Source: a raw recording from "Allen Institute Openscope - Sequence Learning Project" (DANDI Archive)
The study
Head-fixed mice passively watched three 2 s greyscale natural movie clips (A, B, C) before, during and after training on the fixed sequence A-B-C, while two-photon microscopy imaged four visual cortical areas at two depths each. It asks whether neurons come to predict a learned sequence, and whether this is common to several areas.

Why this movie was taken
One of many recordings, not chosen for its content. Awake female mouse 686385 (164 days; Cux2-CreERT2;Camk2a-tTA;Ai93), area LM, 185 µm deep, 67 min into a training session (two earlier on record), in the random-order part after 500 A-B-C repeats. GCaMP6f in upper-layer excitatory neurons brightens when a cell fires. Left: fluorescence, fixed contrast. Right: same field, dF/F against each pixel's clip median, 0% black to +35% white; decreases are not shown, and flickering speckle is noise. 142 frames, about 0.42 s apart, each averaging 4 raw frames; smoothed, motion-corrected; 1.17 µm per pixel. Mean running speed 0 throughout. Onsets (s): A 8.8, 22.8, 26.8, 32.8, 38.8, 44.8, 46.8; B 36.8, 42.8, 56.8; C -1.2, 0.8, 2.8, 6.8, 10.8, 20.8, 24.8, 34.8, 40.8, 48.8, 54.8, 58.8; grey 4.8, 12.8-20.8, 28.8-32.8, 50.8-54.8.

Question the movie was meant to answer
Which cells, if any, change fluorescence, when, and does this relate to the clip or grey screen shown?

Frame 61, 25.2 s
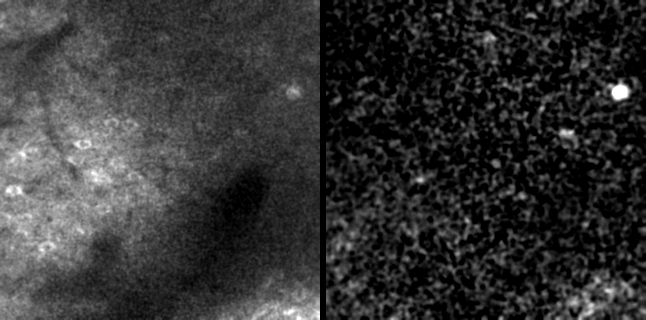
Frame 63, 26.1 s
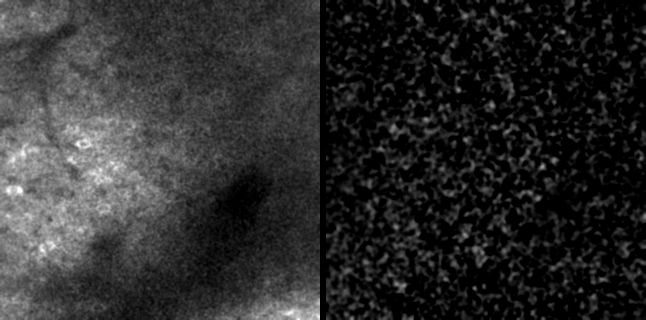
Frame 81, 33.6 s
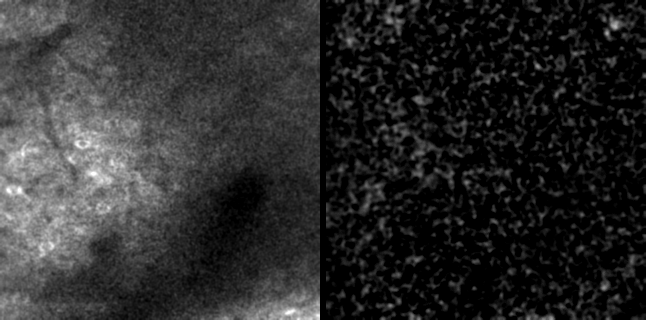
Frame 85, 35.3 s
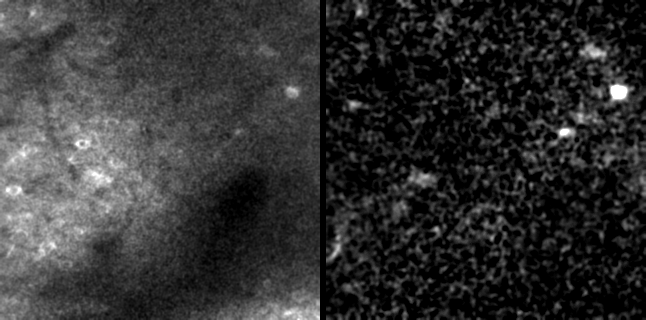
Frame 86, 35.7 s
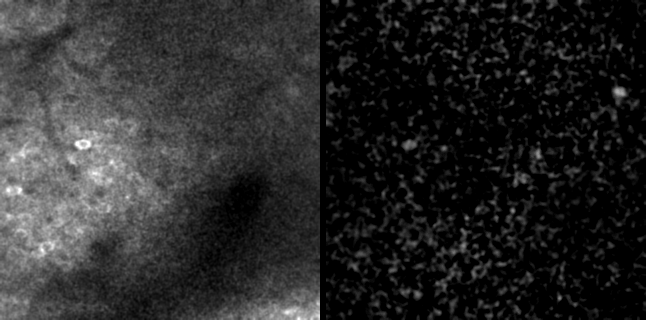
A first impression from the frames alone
The same two spots light together 0.6-0.7 s into two different A clips: a candidate A-responsive pair that the notes missed. Seen in frames: at 23.5 s (A from 22.8 s) two weak spots appear together. At 45.4 s (A from 44.8 s) a weak spot and a short streak appear at what look like the same two places on the contact sheets and close-ups. The delay into A is almost the same. The notes described both events but did not link them, and the summary says A recruits no clearly repeated group. Inference: two weakly active cells, or two dendritic pieces of one cell, may respond to one moment of A in some repeats. Caution: both signals are weak, the pair is not evident at 33.6 s or reported in the other A clips, and two matches among seven A clips could be chance.

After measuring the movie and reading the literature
Two neighbouring brain cells prefer one movie clip
In one mouse's visual cortex, two nearby spots brighten in about a fifth to a quarter of the showings of one film clip and, in the same time window, in none of 60 showings of other clips or grey, including in a recording made before sequence training; whether the two act together is not settled.

The first reader saw two faint spots beside a thin vessel brighten together in two showings of clip A and asked whether they are an A-responsive pair. The spots are real: in frames 57 and 109 they lie in the same places to about one pixel, 5 to 7 noise units above their surroundings, with field shifts of 0.1 px or less. Spot 1 is a ring-shaped soma; spot 2 is a patch across the vessel. Spot 1 also brightens alone in the last A.

Two joint events in seven A clips prove little, so I located the spots in two earlier recordings of the same mouse and area. Matching was good on day 157 (correlation 0.83, 0.74) and weaker on day 158 (0.62, 0.66). The places prefer A there too: pooled p=0.0002 and 0.00015. Of 728 grid positions matched the same way, none exceeds spot 2 and four exceed spot 1. Over all three movies, events above 4 noise units 0.3-1.2 s after onset occur in 5 of 27 A trials for spot 1 and 7 of 27 for spot 2, against 0 of 60 other trials each; discovery trials are included. A C cell matched the same way is C-selective in all three movies.

The evidence is uneven. Spot 1 alone is p=0.075 on day 157 and has no clear event on day 158. Widening the window to 0-2 s adds 1 and 2 events on other stimuli; all three come 2.14-2.17 s after an A onset, perhaps late A responses. Timing is looser than the proposed 0.6-0.7 s.

Whether this is a pair is open. Joint z>4 events occur in 2 of 27 A trials, both the discovery trials, with 1.3 expected by chance. Day 157 shows three clear single-spot events, but A-trial correlations reach 0.65-0.67 on the other two days, and the statistics do not separate coupling from independence. Two neurons is my inference, about 75%.

A preference precedes any A-B-C session on record, so learning is not needed for its origin. What in A drives it, why most repeats fail, and any training effect are untested; eye data and full sessions were unavailable. Frame averaging, clip-median baseline and excerpting blur timing and affect rates but treat all clips alike; no mask pixel saturates.

Sparse, well-timed, unreliable natural-movie episodes are known in V1 [PMC8397750]. The record gives no cell results and searches found no project paper. What remains is an ordinary example in LM of one mouse.

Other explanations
1. Chance match of noisy spots: about 5%. For: only two joint events, chosen after looking. Against: the held-out movies and spatial control.
2. Two parts of one cell: about 20%. For: joint events in frames 57 and 109, and A-trial correlations of 0.67 and 0.65 on two days. Against: four clear single-spot events, three on day 157; spot 1 is a soma. Compartment-specific calcium is not excluded.
3. Artefact of processing: about 5%. Averaging 4 raw frames blurs timing by about 0.4 s but cannot create a preference for A. The clip-median baseline and 1-minute excerpt inflate z and could misstate how often cells respond, but the baseline is the same for all clips. Display clipping: 0 of the mask pixels reach 255. A single plane cannot exclude out-of-focus sources; neighbour masking and ring subtraction do not remove the signal. Motion is 0.1 px or less in the main movie frames tested; it was not measured in the other two.
4. Sequence learning as the origin: under 5%. A preference exists on day 157, before any A-B-C session on record; a later change in strength is untested.
5. Eye movement or arousal deciding which repeats succeed: possible, untested. Running was 0 in all three movies.

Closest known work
Nearest: PMC8397750 (opened, passages). V1 L2/3 GCaMP6s over weeks: cells answer natural movies sparsely, in stochastic, well-timed episodes whose timing is stable and gain unstable, and episodes overlap between neurons. Same: brief, unreliable, clip-timed events with strength differing across days. Differs: V1, 30 trials per session, populations, no A-B-C training. What is left as new is only an example of two sources in LM of one mouse.
PMC8397766 (opened, passages): V1 natural-movie response events change amplitude across sessions. Same: day-to-day change. Differs: V1; emphasis on drift.
PMC10619982 (opened, passages): most V1 and AM-PM cells are tuned to movie segments, also in immobile mice. Same: segment tuning without running. Differs: Neuropixels, AM-PM.
PMC7018721 (abstract only): still images sparsely activate variable V1 populations.
PMC8376248 (abstract only): L2/3 visual cortex ensembles stable over weeks.

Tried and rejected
My first report called the two spots largely independent; the added test does not show this (Fisher p=0.58; 2 joint trials against 1.3 expected), so the claim was narrowed. Against the reading: day-157 spot 1 alone is p=0.075 after masking neighbours, 0.022 before; day-158 spot 1 has no event above z 3.5; day-158 matching is weaker (NCC 0.62 and 0.66); with a 0-2 s window events on other stimuli appear (1 of 60 for spot 1, 2 of 60 for spot 2), the largest z 11.7 at 0.2 s after a B onset; 3 px mask shifts weaken some contrasts (day-157 spot 2: A mean 0.84 against 0.48); spot 1 has only 3 of 27 A events in a 0.4-0.9 s window; the main movie alone gives 7 of 2304 overlapping grid masks with A p<0.001, spot 1 among the best. The 8-of-10 hand count and its binomial values were dropped, because its events were hand-assembled. The other-mouse movie was not analysed.

